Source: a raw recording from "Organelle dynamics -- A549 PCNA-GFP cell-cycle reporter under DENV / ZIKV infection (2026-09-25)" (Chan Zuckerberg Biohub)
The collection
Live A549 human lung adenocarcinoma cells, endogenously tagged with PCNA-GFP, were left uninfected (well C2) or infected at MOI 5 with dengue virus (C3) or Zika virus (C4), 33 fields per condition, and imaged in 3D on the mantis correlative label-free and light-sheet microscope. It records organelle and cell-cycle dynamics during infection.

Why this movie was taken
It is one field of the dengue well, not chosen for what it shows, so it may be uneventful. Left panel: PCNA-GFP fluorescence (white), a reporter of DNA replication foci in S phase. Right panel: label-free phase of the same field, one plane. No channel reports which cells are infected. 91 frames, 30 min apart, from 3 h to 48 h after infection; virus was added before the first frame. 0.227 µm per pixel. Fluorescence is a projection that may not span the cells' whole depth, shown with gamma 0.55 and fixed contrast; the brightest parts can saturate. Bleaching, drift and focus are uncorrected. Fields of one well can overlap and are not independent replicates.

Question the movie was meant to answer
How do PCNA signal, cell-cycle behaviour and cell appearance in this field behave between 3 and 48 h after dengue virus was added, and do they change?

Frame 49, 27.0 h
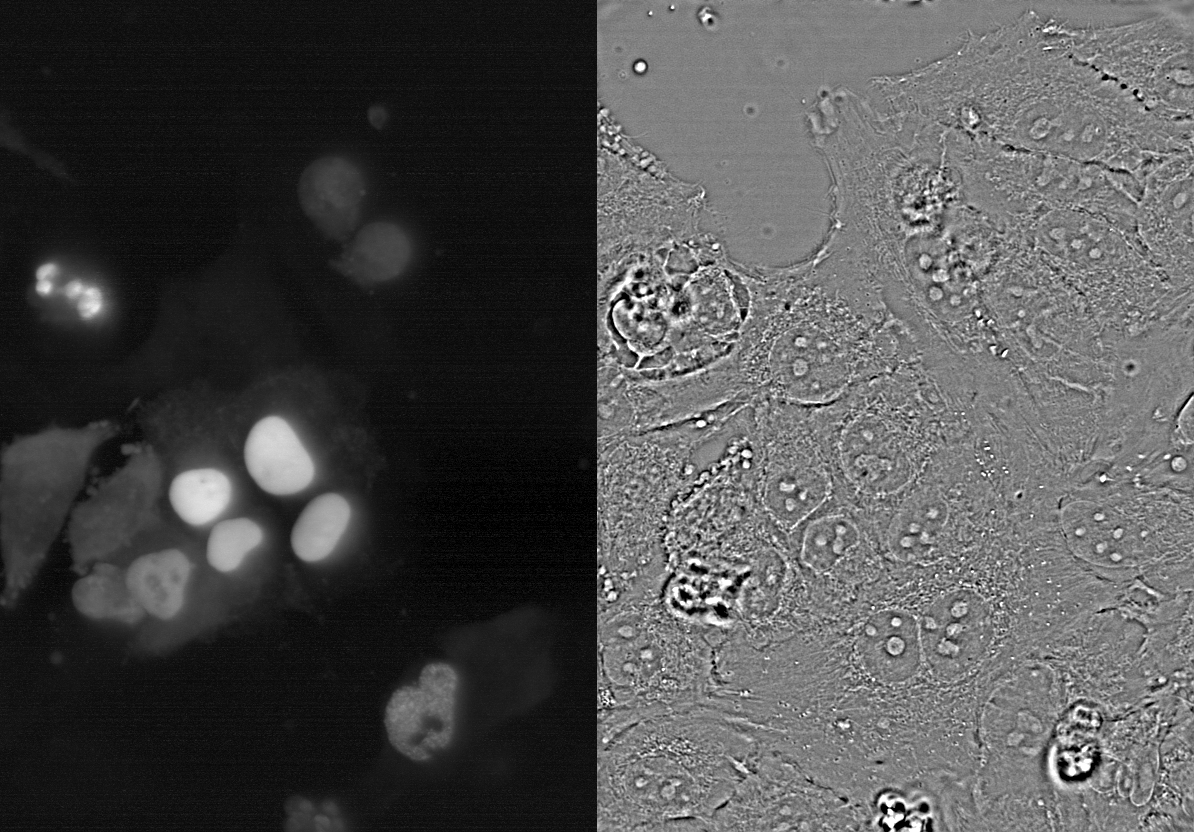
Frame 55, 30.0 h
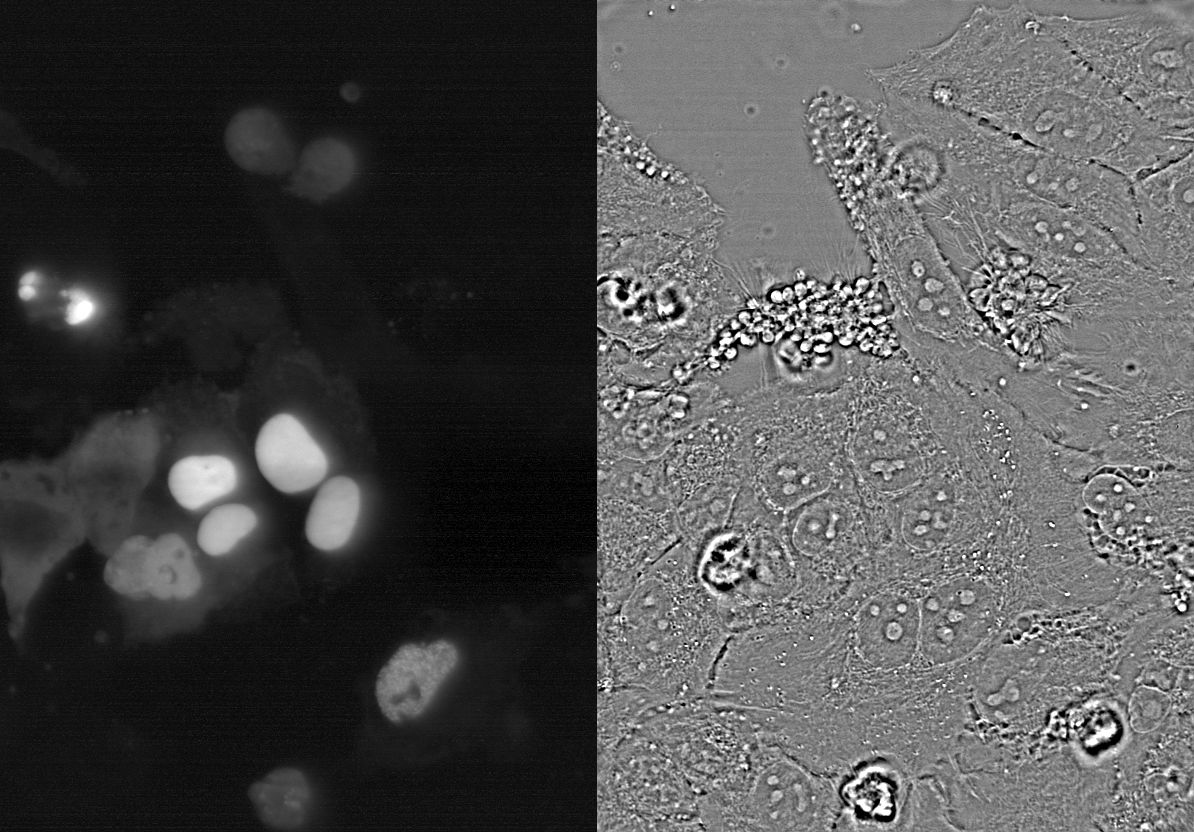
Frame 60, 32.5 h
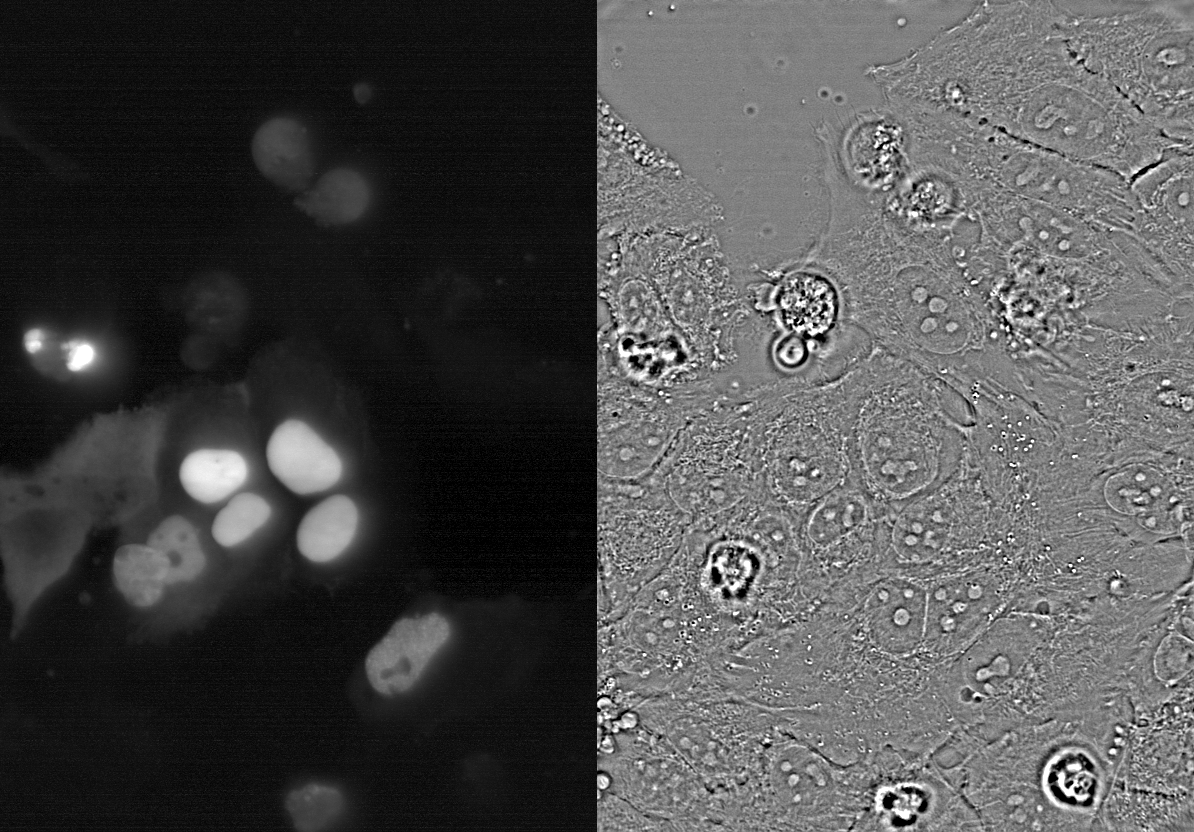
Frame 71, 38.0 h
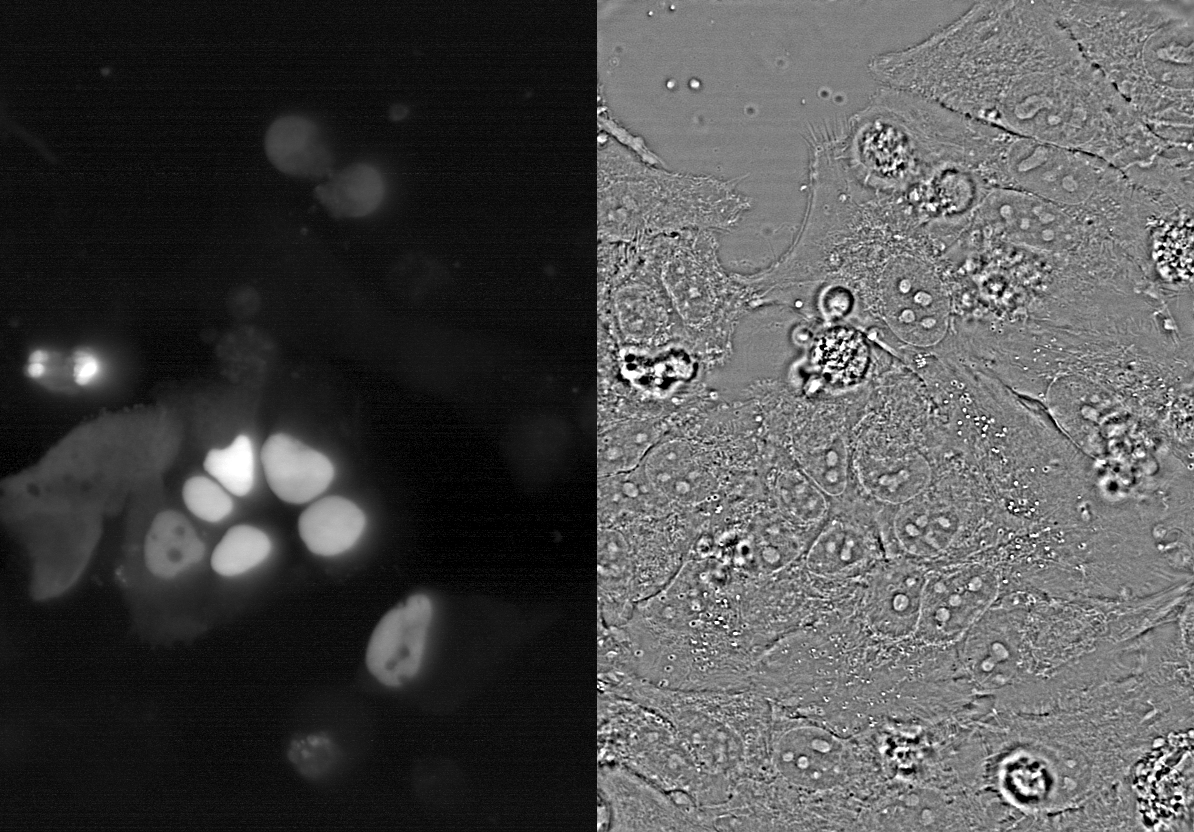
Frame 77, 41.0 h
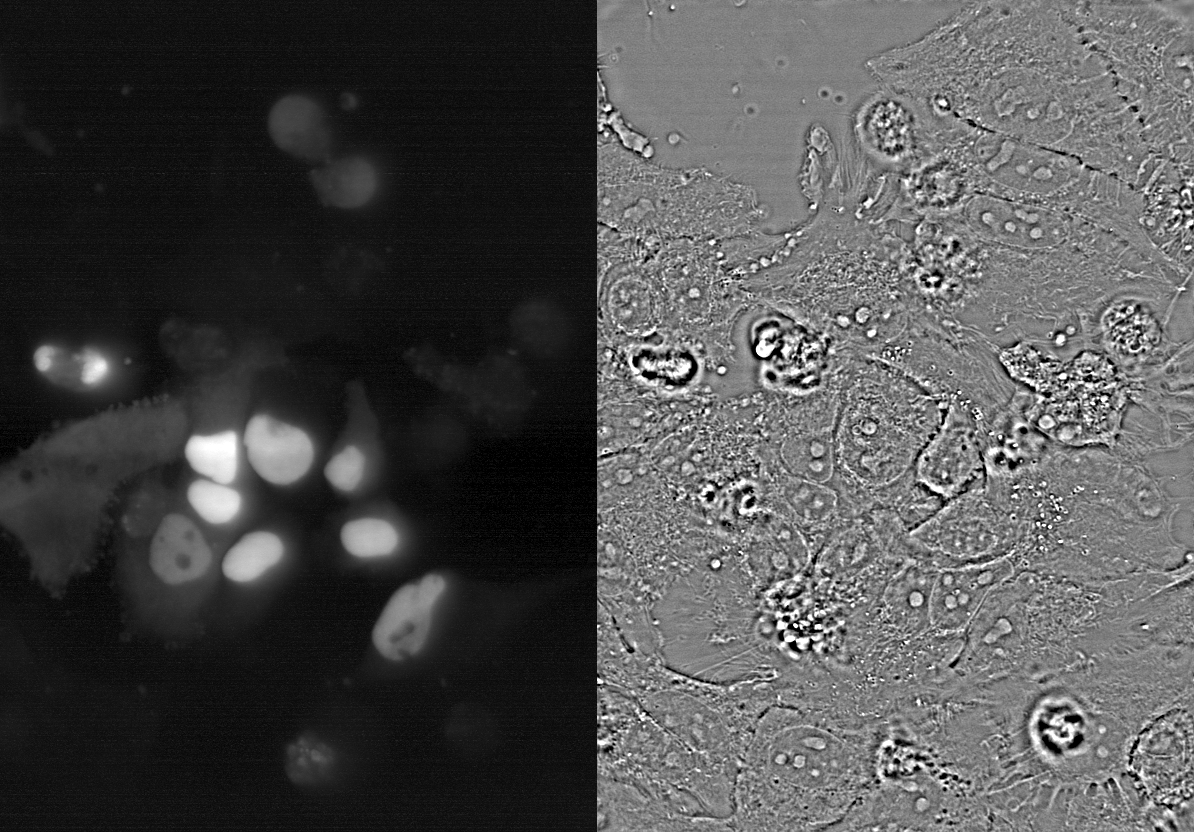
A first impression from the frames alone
PCNA stays diffuse through daughter cells for about 20 h after mitosis. Seen: after a normal-looking S phase, G2 and division, neither daughter regains a bright nucleus; small dark spots, but no clear nucleus, show in the diffuse signal. Lower-left daughters born about 10 h earlier regained nuclear PCNA within half an hour. ER-like neighbours concentrated GFP in nuclei at 34.5 and 41 h, so import is not lost field-wide. Possible causes are cell-specific import failure, loss of PCNA retention, cleavage of the tagged protein, or persistent nuclear leakiness. Infection could cause any of these, but none is shown.

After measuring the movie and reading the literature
Some dengue-well daughter cells fail to refill nuclei
In a dengue-exposed well, 3 of 7 measured cell divisions gave daughters whose new nuclei refilled with the DNA-replication protein PCNA slowly (1) or hardly at all (2), against 0 of 7 divisions in uninfected cells; whether the virus causes this is untested.

Tests not run come first. Nothing here shows which cells are infected; nucleoporins, an import reporter, the 3D stacks and the Zika well were not examined, and my tool calls are spent. Cause is therefore untested.

PCNA is nuclear in interphase, freed into the whole cell at envelope breakdown, and normally re-imported as daughters form. Two daughters in this dengue field do not complete that step. The mother's nucleus was bright and her cytoplasm near background an hour before rounding; she divided with a visible plate at 26.5 h. For about 20 h neither daughter regained a bright nucleus. Phase shows nuclei, with the dark GFP spots on nucleoli in 8 of 8 cases. In the right daughter nuclear signal was 0.6 of cytoplasmic at 6 h and 1.2 at 18.5 h; one left-daughter reading of 1.76 overlaps the lowest control.

Of seven dengue-well divisions measured, three were impaired: this one, one at 17.5 h in field 0155 (ratio 0.6 at 1 h, about 1 by 9.5 h) and one at 30 h in field 0384, which was delayed rather than blocked (1.15 at 1.5 h, 2.7 at 6.5 h). None of seven uninfected divisions was (at least 1.7 at 2 h; four followed frame by frame were bright by 1 h). Three measured early dengue divisions, and four more judged by eye, recovered. So did one at 19.5 h, and ER-like neighbours at 33.5 and 40 h. With those included the difference is not statistically secure.

The dark-then-equal course in field 0155 suggests re-sealed nuclei that cannot actively import and slowly leak. Cleaved free GFP fits poorly, because mothers held little cytoplasmic GFP and free GFP should not stay excluded. A generally failing cell is the strongest rival, since death is common here.

Could the projection produce this? It blends overlying cytoplasm with nucleus, so thick or overlapping cells can push ratios towards or below one, and the main-movie values of 0.6-0.8 may be partly geometry. It would hardly erase a nucleus as bright as in controls, handled identically. The stacks could settle it.

Nearest work is nucleoporin loss in dengue-infected Huh-7 cells (PMC7354628); Nup62 loss in mitosis impairs daughter import (PMC13561880). What may be new is a defect revealed by division. None of the open papers found reports it. Scoring every late division in all 33 fields per well, then staining antigen and nucleoporins, would decide.

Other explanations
1. General sickness or early dying (loss of ATP or Ran gradient): much death in this well and affected daughters later die or bleb; against, they spread and lived about 10-20 h, and field 0384 partly recovered. 25%; could itself follow infection.
2. Cleaved tagged protein: fits N/C about 1; against, mothers had little cytoplasmic GFP just before division (ratios at least 11.9) and free GFP should not stay excluded for hours in field 0155. No blot possible here. 8%.
3. Low retention in G1 or quiescence: control daughters are nuclear at +2 h; PMC5464964 describes nuclear PCNA in interphase. 7%.
4. Projection or geometry: it could lower N/C where cytoplasm is thick or cells overlap, but hardly hide a nucleus as bright as controls. 5%.
5. Nuclear rupture or incomplete sealing: would equalise fast, unlike field 0155; possible in the main movie. About 5%.

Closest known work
Nearest: PMC7354628 (opened): DENV/ZIKV infection, NS2B3-linked loss or cleavage of Nup153, Nup98, Nup62 or TPR in Huh-7 at 12-48 h. Same: virus, timing, a plausible pore lesion. Differs: fixed or bulk cells; no PCNA, mitosis or live import assay in the passages read. Left as new: a possible re-import failure visible only after division, in 2-3 divisions.
PMC13561880 (opened): Nup62 degradation in mitosis gives poor import and small daughter nuclei. No virus.
PMC9287670 (opened): ZIKV displaces FOXG1-GFP from nuclei in A549; SOX1/2 unaffected; not tied to mitosis in the passages read.
PMC9640912 (opened): released GFP-NLS enters nuclei of DENV-infected U2OS cells; counts against a general import block.
PMC5464964 (opened): endogenous PCNA nuclear in interphase; no virus.
PMC3737158 (abstract only): rhinovirus 3C, nucleoporin cleavage and mislocalised nuclear proteins.

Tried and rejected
Spliced or repeated frames: frame differences stay 5.2-8.6, no zero or jump at f49. Saturation: affected cells are dim. Missing nuclei: rejected by phase. Slow refilling as ordinary: not seen in 7 control divisions. A strict 'later is worse' rule: rejected by the 19.5 h recovery. Two control cytoplasm regions fell on or near background (N/C 669 and 19.8) and are unused; the 8.7 control value also has dim cytoplasm (1.9). Bleaching was not measured separately; it cannot by itself change a ratio within one frame. That the ER-like neighbours are a viral-protease reporter line (as in PMC9640912) is a guess; if so, they are infected cells importing a smaller cargo normally, which would count against a general import block.

